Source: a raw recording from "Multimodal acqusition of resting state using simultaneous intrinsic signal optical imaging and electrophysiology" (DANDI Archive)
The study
The sensorimotor cortex of two anaesthetised squirrel monkeys was recorded at rest, over 35 sessions, with intrinsic signal optical imaging and a 32-channel linear electrode array at the same time, so that spontaneous blood-related fluctuations can be compared with local neural activity.

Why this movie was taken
It is one session of that collection, not chosen for any event: monkey W, adult male, 6 years old, array in a somatosensory site, no stimulus. No dye is used. Left: a still reference photo of the surface vessels, the same in every frame. Right: change in reflected 630 nm light; mid-gray is no change, darker usually means more deoxygenated haemoglobin, brighter less. This is a slow, indirect sign of neural activity and does not resolve single cells. Harsh black-and-white speckle is likely glare, the electrode or noise. Imaging was at 2 Hz with 2 raw frames averaged, so 1 s per frame, 0 to 159 s of the clip (raw frames 745-1064 of 1810). The authors' processed dR/R, apparently filtered to slow fluctuations, is shown lightly smoothed at fixed contrast, ±0.048%. No motion correction was added; scale not recorded; the view may be rotated or mirrored; the electrode signals are not shown.

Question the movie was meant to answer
Does reflectance of the resting cortex change without a stimulus, and if so where, when and in which direction, in tissue and in vessels?

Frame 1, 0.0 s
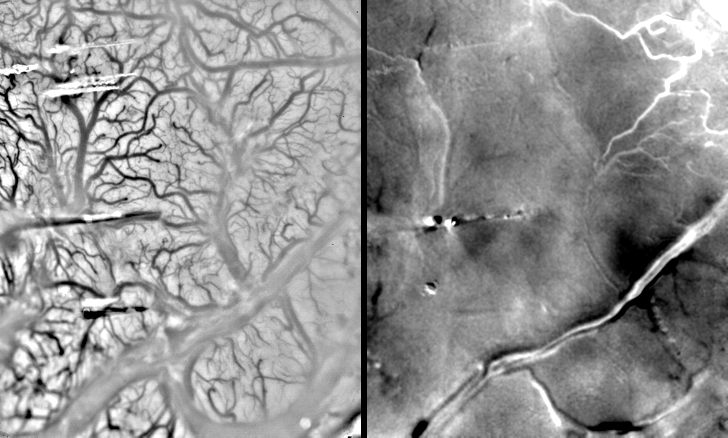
This is living somatosensory cortex in an anaesthetised squirrel monkey: neurons and glia supplied by surface arteries that dive into capillary beds, and drained by veins that gather into large trunks like the one crossing the field. When neurons become more active, they consume oxygen, and arterioles normally dilate so that incoming blood washes out deoxyhaemoglobin. Because deoxyhaemoglobin absorbs 630 nm light strongly, reflectance follows the balance between oxygen use, flow and blood volume, lagging neural activity by seconds. The experiment asks how this balance drifts without a stimulus, while the array samples neural activity at one site.

The cortex is already uneven as the clip opens. Blood in the large trunk and in a branching vessel tree reflects more than baseline, consistent with less deoxyhaemoglobin. Fine branches converging on a draining vessel are probably venules. The thicker branch beside them runs on from a distal surface vessel, beneath another large vessel that does not share its brightness, and it does not narrow toward the venules; it could be a tributary vein or an artery, where calibre could also contribute. Lengthwise streaks within the trunk may be streams of differently oxygenated blood from separate tributaries, although slight vessel movement could mimic them. Tissue beside the trunk is darker, suggesting more deoxyhaemoglobin or blood volume there, while most parenchyma lies near baseline with faint mottling. One frame cannot tell whether these differences are rising or falling.

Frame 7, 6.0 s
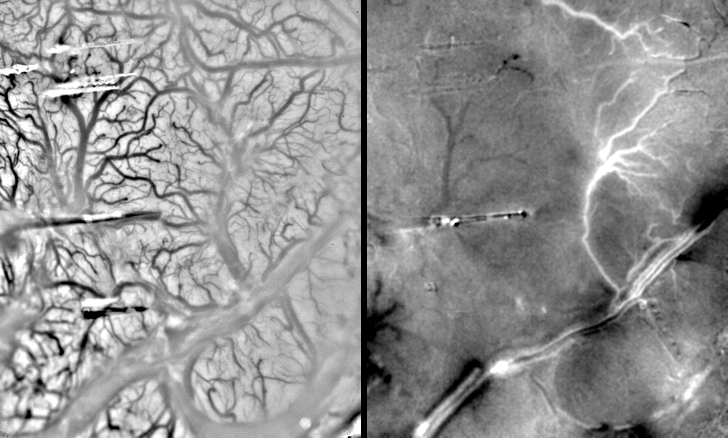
A wave of better-oxygenated blood is probably draining from this patch of cortex, with no stimulus given. The fine venules brighten first; from about 3 s the collecting vein they feed brightens along its length to its junction with the trunk, and keeps strengthening to 6 s. Only a narrow stripe along one side of the broad vein changes near the trunk, as an unmixed stream would, although a separate vessel running along it is possible. The venule-first order fits inflow exceeding oxygen use upstream, so deoxyhaemoglobin falls in the capillaries and then in the veins draining them. The dark tissue beside the trunk returns toward baseline, before small tributaries there brighten at 5 to 6 s.

As these veins deliver their blood, the trunk gains extra parallel bright streaks, strengthening the case for unmixed streams. The thicker branch meets the same collecting vein and brightens near it while its distal source fades, so it is more likely a venous tributary than an artery.

The rest of the field does not follow: a vessel tree near the array swings from bright to slightly dark, a tributary across the trunk fades, and tissue at the trunk's far end darkens. The field average stays near zero throughout, probably because it was subtracted, so a swing shared by all the cortex would not show. Local neural activity, vasomotion or systemic changes could each drive this pattern.

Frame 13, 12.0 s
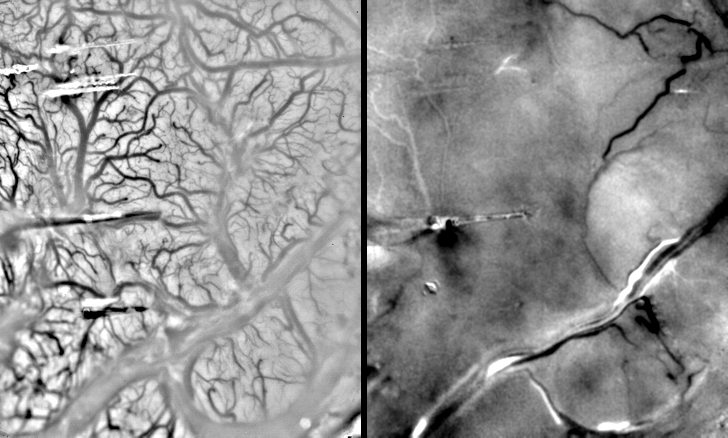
The wave of apparent oxygenation passes its peak in the venules and collecting vein at about 7 s and is nearly gone from the vein by 10 s; the vein is slightly dark by 12 s. Meanwhile, the tissue between this vein and the trunk brightens from about 9 s into a broad patch, suggesting less deoxyhaemoglobin or blood volume there. Its sharp edge along the vein may mark a boundary between microvascular territories. Tissue brightening after the vein does not fit the simple capillary-to-vein washout I proposed at 6 s.

The thick branch and the surface vessel beyond it reverse from bright to very dark, starting at the distal end near 7 to 8 s and reaching the collecting vein by about 9 to 10 s. The strong darkening stops sharply where the branch meets the vein, which reopens the arterial reading I discounted: an artery could be dilating, although deoxygenated venous blood, diluted at the vein, remains possible.

Across the trunk, one tributary darkens while another brightens, and adjacent bright and dark streaks sharpen within the trunk, so drainage remains locally mixed. Cortex beside the base of the array darkens strongly from about 10 s, suggesting a separate local rise in deoxyhaemoglobin or blood volume.

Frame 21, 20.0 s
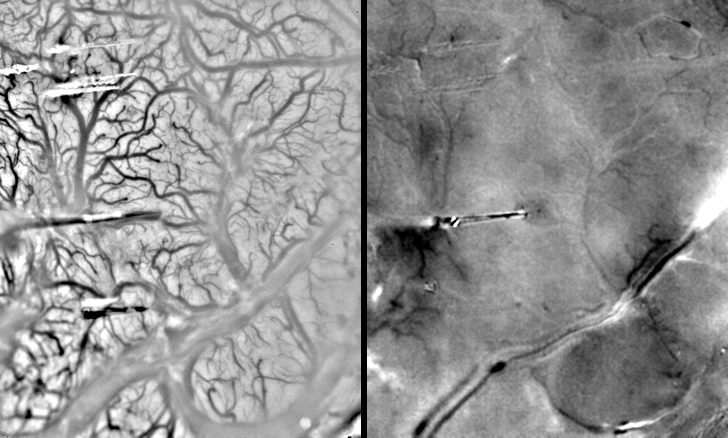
The cortex is passing into the opposite phase, with deoxyhaemoglobin or blood volume probably rising in several small territories. In the patch between collecting vein and trunk, venules stay dark from 13 to 17 s while the tissue remains bright; the tissue fades by 19 s and is partly dark by 20 s. Veins again lead tissue, as in the bright phase, so these surface veins may largely drain blood from elsewhere or from deeper layers.

The thick branch loses its strong darkening between 13 and 15 s, turns faintly bright at 16 to 17 s, then nears baseline. The collecting vein is darkest at 13 to 14 s, about 3 s after the branch and roughly half as strongly, then recovers by 20 s. That delay and weakening fit dark venous blood diluted by local venules, though a brief arterial dilation is not excluded.

Small tributaries beside the trunk darken from about 13 to 15 s, followed by the tissue around them. Tissue enclosed by vessels across the trunk darkens too, while branching vessels near the array base stay dark. Meanwhile, the trunk's far end swings from dark to very bright, so drainage remains out of step; vessel movement could exaggerate this.

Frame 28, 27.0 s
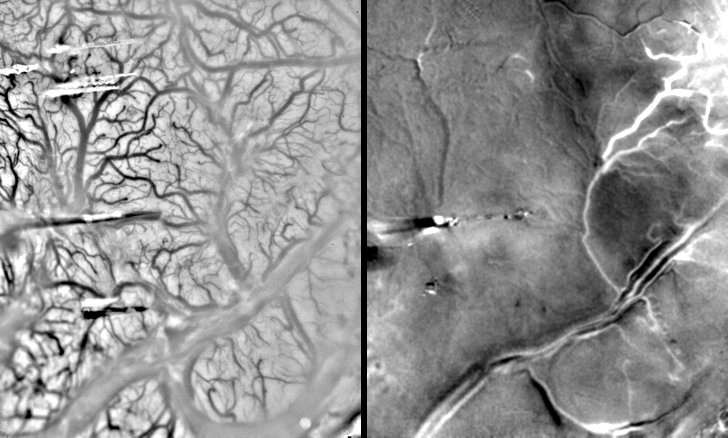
A second, stronger pulse of apparently oxygen-rich blood is probably draining through the collecting vein, while the tissue beside it gains deoxyhaemoglobin or blood volume. Faint brightening appears in the upstream branches at 21 to 22 s. By 24 s the thick branch and its side branches are intense, and the collecting vein then brightens progressively to the trunk by 27 s. This upstream-to-trunk order makes the thick branch more likely a venous tributary, further weakening the arterial reading I reopened at 12 s, though a change in calibre could contribute.

The patch between collecting vein and trunk darkens from 21 s, is darkest around 24 to 25 s, then eases slightly as fine venules within it brighten. This opposition supports a source for the vein's blood outside the patch.

Across the trunk, the enclosed tissue and a small tributary brighten. Near the array, the dark tissue largely recovers, while the trunk's far end loses its broad brightness and becomes streaked. Local activity, vasomotion or systemic fluctuation remain possible drivers.

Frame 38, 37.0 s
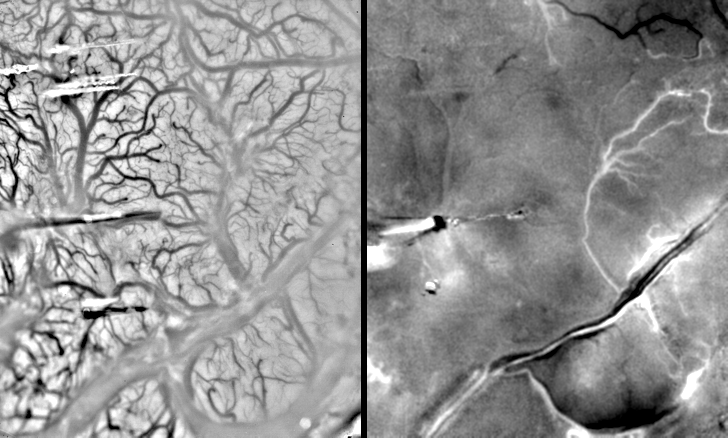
The second oxygenation pulse peaks and subsides, and the tissue beside the collecting vein recovers after it. The vein and its thick branches stay intense from about 29 to 32 s, fade from 34 s and are still moderately bright at 37 s, so this pulse outlasts the first. The dark patch eases gradually and nears baseline by 37 s. Fine venules rising within it are already bright while it is dark, which weakens my view that the vein's blood comes from outside the patch. Those venules may drain deeper cortex, or the darkness may partly reflect extra blood volume.

Across the trunk, the enclosed territory reverses: its tissue darkens along the rim from about 34 s and strongly by 37 s, while its bordering vessel turns from dark to bright. A separate surface vessel beyond the thick branches also darkens. Tissue near the array brightens in patches. These changes differ in timing and place, so local supply or oxygen use must vary. They do not exclude a systemic swing underneath, because the field average is held near zero and some opposition between territories could follow from that alone (PMC4923135).

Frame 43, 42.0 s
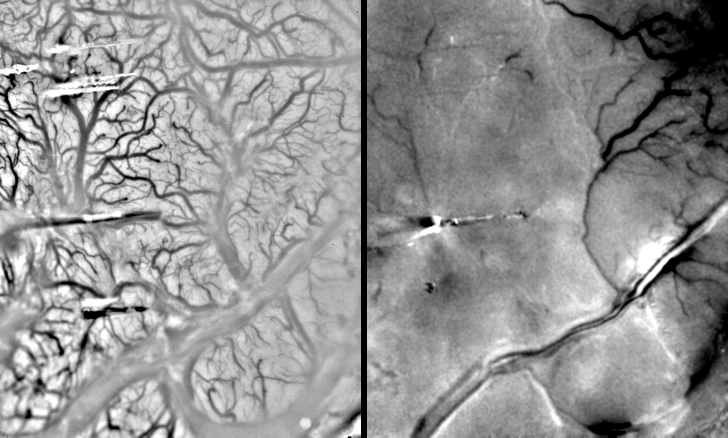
Blood carrying more deoxyhaemoglobin is probably now draining through the same venous tree that held the second oxygenation pulse. The thick branches lose their brightness by 39 s, when one begins to darken upstream. The branches are clearly dark by 40 s, and darkening extends down the collecting vein to near the trunk by 41 to 42 s. This upstream-to-trunk order again favours a venous tributary over a dilating artery, although greater blood volume could deepen the signal.

Cortex around the separate surface vessel beyond the branches darkens strongly from about 37 to 38 s, before the branches do, while tissue between the collecting vein and trunk brightens. This revives an outside source for the vein's blood, possibly that darkening cortex, which I had downplayed at 37 s.

Across the trunk, the enclosed tissue largely recovers, leaving a dark rim, while neighbouring small tributaries darken from 39 to 40 s and a bright vessel beyond turns dark. Tissue below the array also shifts from bright to slightly dark. Adjacent territories remain out of phase; the cause is still unresolved.

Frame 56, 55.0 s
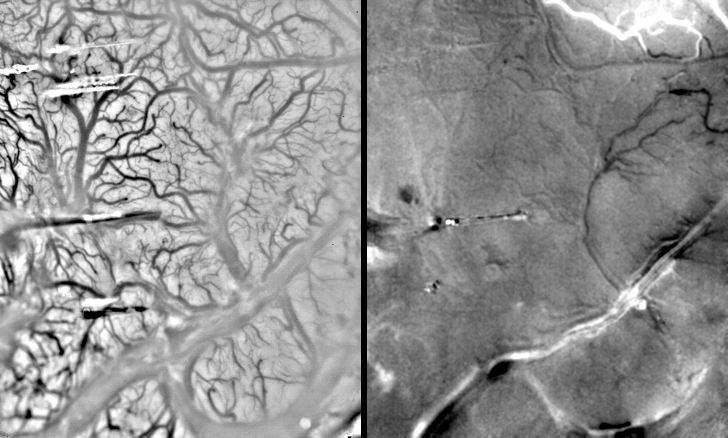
The cortex beyond the thick branches swings from apparent deoxygenation to the opposite state, while the venous tree beside it recovers slowly. The separate surface vessel there begins to brighten by 48 s and is intense by 53 to 55 s. Its surrounding tissue loses its darkness by about 48 to 51 s, then brightens around the vessel. This fits inflow overtaking oxygen use, although a calibre change could contribute to so sharp a vessel signal. The thick branches and collecting vein fade gradually from about 48 s and remain slightly dark at 55 s; that lag is compatible with drainage from this cortex, but does not establish it.

The trunk nevertheless brightens through and beyond the junction, so other tributaries probably supply its better-oxygenated streams. Beside it, the bright tissue gives way to a dark strip by 51 s, while a small tributary opposite turns from bright to dark. The enclosed territory's rim vessels do the reverse. Tissue between array and collecting vein darkens only briefly, around 48 to 51 s. The driver of these local swings remains unknown.

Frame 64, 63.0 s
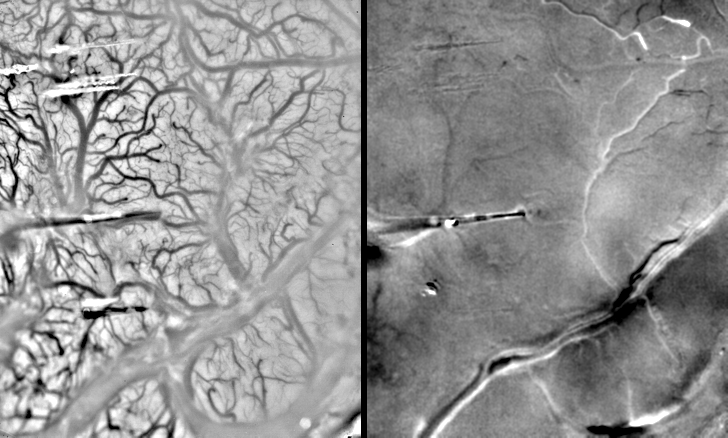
A third pulse of apparently better-oxygenated blood is probably entering the collecting vein, this time by a different tributary. The separate surface vessel is still bright when a branch leading from its end toward the vein brightens at about 58 s. The vein loses its darkness by 59 to 60 s, then is bright to the trunk by 62 to 63 s as the surface vessel fades. This sequence strengthens the drainage link I left open at 55 s, although an artery crossing the vein is not excluded. The earlier thick branches only fade. At 58 s, bright and dark lines lie side by side in the lower vein, probably unmixed streams from the two sources.

Tissue beside the vein brightens only by 62 to 63 s, again after the vessel. The trunk junction instead turns dark, so other tributaries or slight vessel movement must contribute. Across the trunk, cortex darkens from 58 s while its small tributaries turn bright, so tissue and veins remain out of phase.

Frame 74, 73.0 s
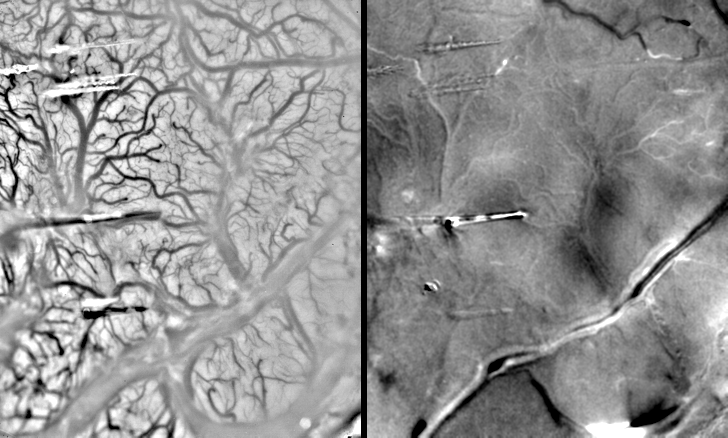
The third pulse of apparently better-oxygenated blood ends, and cortex flanking the collecting vein probably gains deoxyhaemoglobin or blood volume. The vein stays bright through 66 s, fades from 68 s and is largely lost by 71 s; its newer feeder outlasts it, to about 73 s. Tissue beside the vein, brightest around 65 to 66 s, fades while fine venules within it darken at 68 to 70 s, then darkens in focal patches on both sides of the vein by 73 s. Venules again lead tissue. The separate surface vessel, faded at 63 s, partly rebrightens from 66 to 70 s before much of it turns dark by 73 s.

Across the trunk the swing is opposite: tissue is darkest near 65 to 66 s, recovers by 70 s and brightens by 73 s, while its small tributaries turn from bright to dark. The junction also goes from very dark to bright, and the vessel tree above the array from dark to bright. Each territory keeps its own timing, but part of this opposition may come from the field average being held at zero, so a shared systemic swing is not excluded; neural activity and vasomotion remain indistinguishable.

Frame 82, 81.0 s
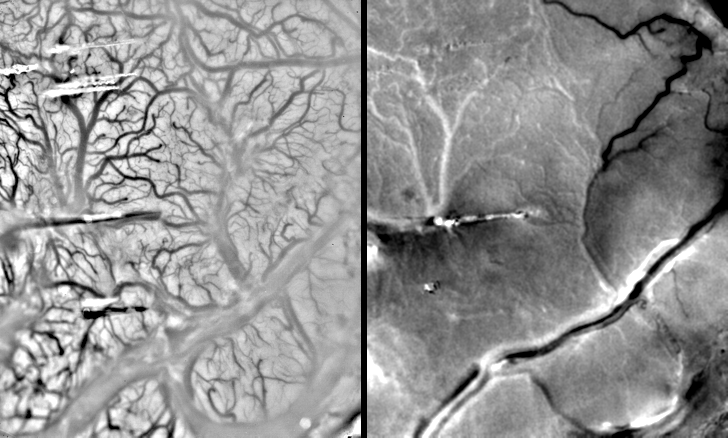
Blood with more deoxyhaemoglobin is probably now draining along the route used by the third oxygenation pulse. The separate surface vessel beyond the thick branches was already partly dark; its dark segment lengthens and the feeder darkens by 75 to 76 s. The collecting vein darkens from 76 to 77 s almost together along its length, to just short of the trunk, and is darkest at 80 to 81 s. Both phases taking one path, with the vein later, strengthens the drainage link, but the dark line thins toward the trunk, where a vein should widen, so a dilating artery remains possible.

The focal dark tissue flanking the vein is darkest around 74 to 78 s and persists to about 80 s, leaving a paler shade across the patch between vein and trunk. Here tissue darkens before the vein, contrary to the venule-first order I noted at 73 s, and the two are dark together rather than opposed.

The vessel tree above the array brightens steadily while cortex just below it darkens. Tissue near the trunk's far end brightens by 80 to 81 s, the enclosed territory fades, and a dark stream lengthens within the trunk. Neighbouring territories thus remain out of phase, with no driver identified.

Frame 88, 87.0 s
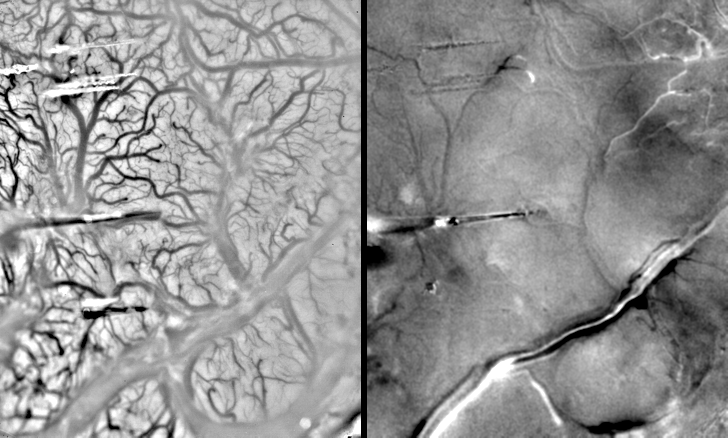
The dark phase in the separate surface vessel and its feeder ends abruptly, probably as better-oxygenated blood replaces deoxygenated blood or as the vessel's calibre changes. The feeder weakens at 84 s and turns bright by 85 to 86 s, while the vessel's far end is still dark at 85 s. That order does not fit one bolus moving from the far end; side branches brightening at 85 to 86 s could supply the blood, and an artery remains possible. The collecting vein stays faintly dark, and by 86 to 87 s its darkness reaches the trunk, easing the objection I raised at 81 s.

Cortex beside the feeder darkens most at 83 to 85 s, then eases, so here the vessel leads tissue again. Across the trunk, tributaries and surrounding tissue darken from about 84 s as the enclosed territory brightens and its rim vessels swap states. The trunk's dark stream gives way to bright streaks, though slight vessel movement could contribute. Below the array tissue largely recovers, while the tree above turns slightly dark.

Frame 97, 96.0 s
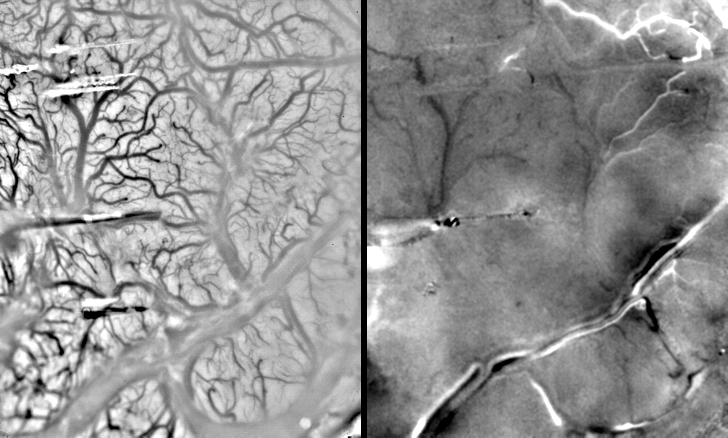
The feeder is probably changing calibre, or carrying rapidly alternating blood, rather than simply passing on the surface vessel's blood. It is bright through 90 s, dark along its length at 92 to 94 s and bright again by 96 s, while the surface vessel beyond brightens and becomes intense. The collecting vein responds only weakly: its upper stretch and the venules joining it brighten slightly near 90 s, then fade to faintly dark by 94 to 95 s, about a second behind the feeder. So weak a response loosens the drainage link I favoured at 63 and 81 s, and keeps an artery with vasomotion plausible.

The dark cortex beside the feeder recovers by 90 s, but a focal patch across the collecting vein is darkest around 92 to 93 s. Cortex bordering the trunk then darkens from 92 s, strongly by 96 s, suggesting more deoxyhaemoglobin or blood volume.

Across the trunk, one tributary turns from dark to bright by 92 s as its surrounding tissue recovers, while its neighbour stays dark. The enclosed tissue fades as its rim vessel brightens. The tree above the array darkens, while tissue farther along the array side brightens. Territories remain out of phase.

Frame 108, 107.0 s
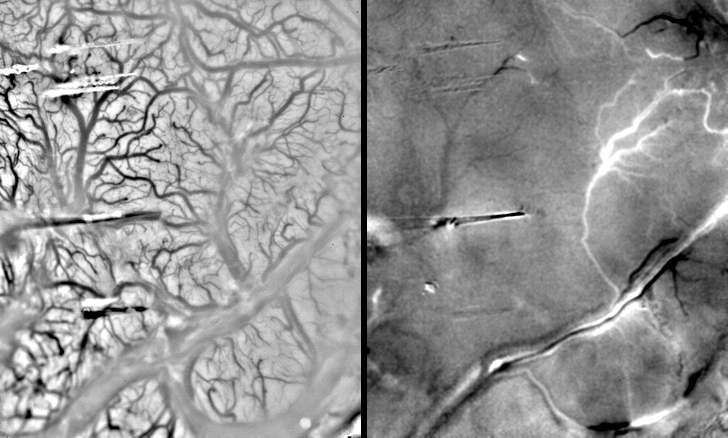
A fourth pulse of apparently better-oxygenated blood is probably passing from the surface vessel through its feeder into the collecting vein. The surface vessel is already intense when the feeder strengthens at 98 s. By 100 s the feeder is intense and the vein carries a fine bright line, which strengthens to the trunk by 105 to 107 s. The trailing edge follows the same route: the surface vessel darkens from 105 s, and the feeder's upstream end fades by 107 s. This revives the drainage link I weakened at 96 s, though an artery is not excluded.

Side branches and fine venules draining toward the vein brighten at 105 to 107 s, as the dark cortex between vein and trunk recovers, so local washout probably adds to the inflow.

Across the trunk, a small tributary turns from bright to dark, while the enclosed tissue darkens beneath a brightening border and a bright central venule. The tree above the array loses its darkness as cortex at the trunk's far end darkens. Territories remain out of phase.

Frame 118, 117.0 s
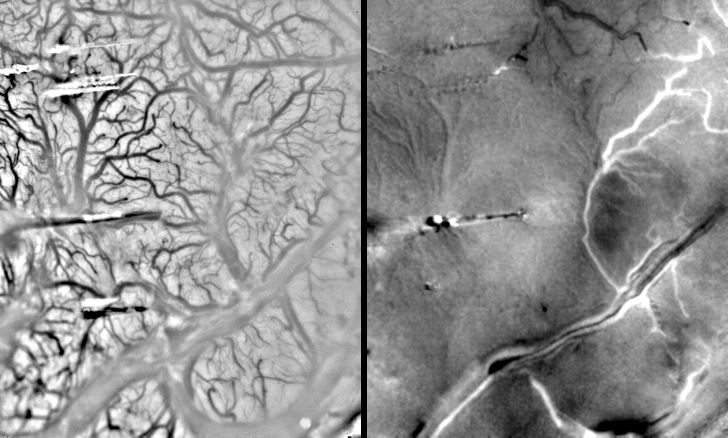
A fifth pulse of apparently better-oxygenated blood is probably entering the collecting vein, after the fourth washes out and leaves the patch between vein and trunk bright at 110 to 112 s, when the vein is faintly dark. The thick branches and feeder brighten at 114 to 115 s and the vein is bright to the trunk by 117 s, again upstream first. The surface vessel beyond stays partly dark while a neighbour is intense, so the pulse need not come from that vessel alone. The patch darkens strongly beside the vein by 117 s, as in the second pulse. Tissue brightening after one pulse and opposing the next suggests linked but delayed local flow and oxygen use. Only about 10 s separates these pulses, within known vasomotion timescales, although filtering may shape the timing.

Small tributaries on both sides of the trunk, very dark through 112 s, turn bright by 117 s, while the trunk's upper stretch darkens. Cortex at the array tip brightens, though array movement could contribute.

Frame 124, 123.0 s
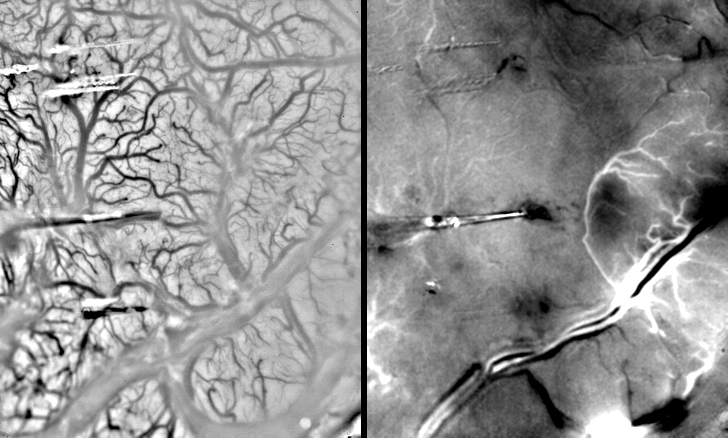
The collecting vein probably switches its supply of better-oxygenated blood from the distant feeder to local venules. The surface vessel beyond the feeder loses its brightness by 119 s. The feeder fades from that end toward the vein, shrinks to a faint line by 120 s and is thin and dark by 121 to 123 s. The vein nevertheless stays bright, because the thick branches and fine venules joining it remain bright or strengthen. This supports the local washout I proposed at 107 s, although an artery constricting in the feeder remains possible. The patch between vein and trunk stays dark in its core through 123 s even as venules brighten across it, so venous washout and the tissue signal are separate here.

Tributaries and cortex on both sides of the junction brighten strongly, yet the trunk's upper stretch turns black and the darkness spreads into adjacent tissue. Across the trunk, the enclosed tissue brightens as one bordering vessel turns dark. A compact dark spot appears in the cortex at the array tip. The fine vessels show no paired bright and dark edges, so bodily movement of the cortex does not explain these extremes; large changes in oxygenation or blood volume, or local displacement of the trunk or array, remain possible.

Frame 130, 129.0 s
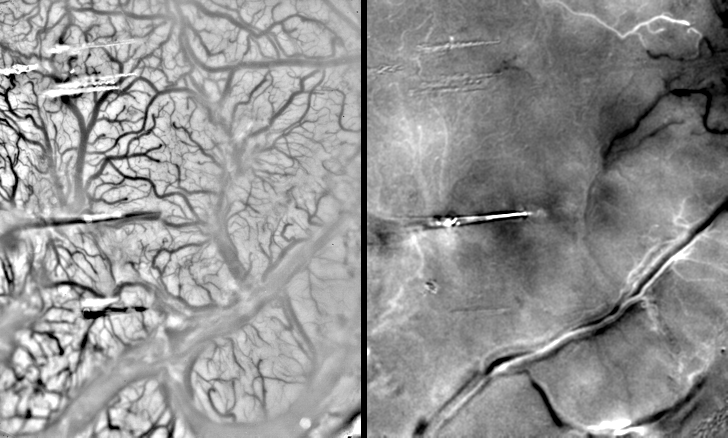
The fifth pulse of apparently better-oxygenated blood ends, and blood carrying more deoxyhaemoglobin probably follows it down the same venous tree. The collecting vein dims from 125 s and loses most of its brightness by 127 s. Cortex around its upper end darkens at 125 to 126 s, before the thick branch stands out dark from 127 s; a thin dark line extends down the vein toward the trunk by 129 s. Tissue leading vessel here fits local oxygen use outpacing inflow, with venous drainage following, but arterial dilation is not excluded.

The patch between vein and trunk partly recovers from 126 s as its venules fade, its core last, again opposing the vein. The separate surface vessel turns from dark to bright from about 125 s, out of phase with the thick branch, so they need not share blood.

Bright junction tributaries, the black upper trunk and bright enclosed tissue all subside together from about 127 s, as does the dark spot at the array tip. Such joint timing could reflect a shared change in pressure or blood volume; the fine vessels still show no sign that the cortex moved as a whole. Cortex below the tip meanwhile darkens from about 125 s, a separate local change.

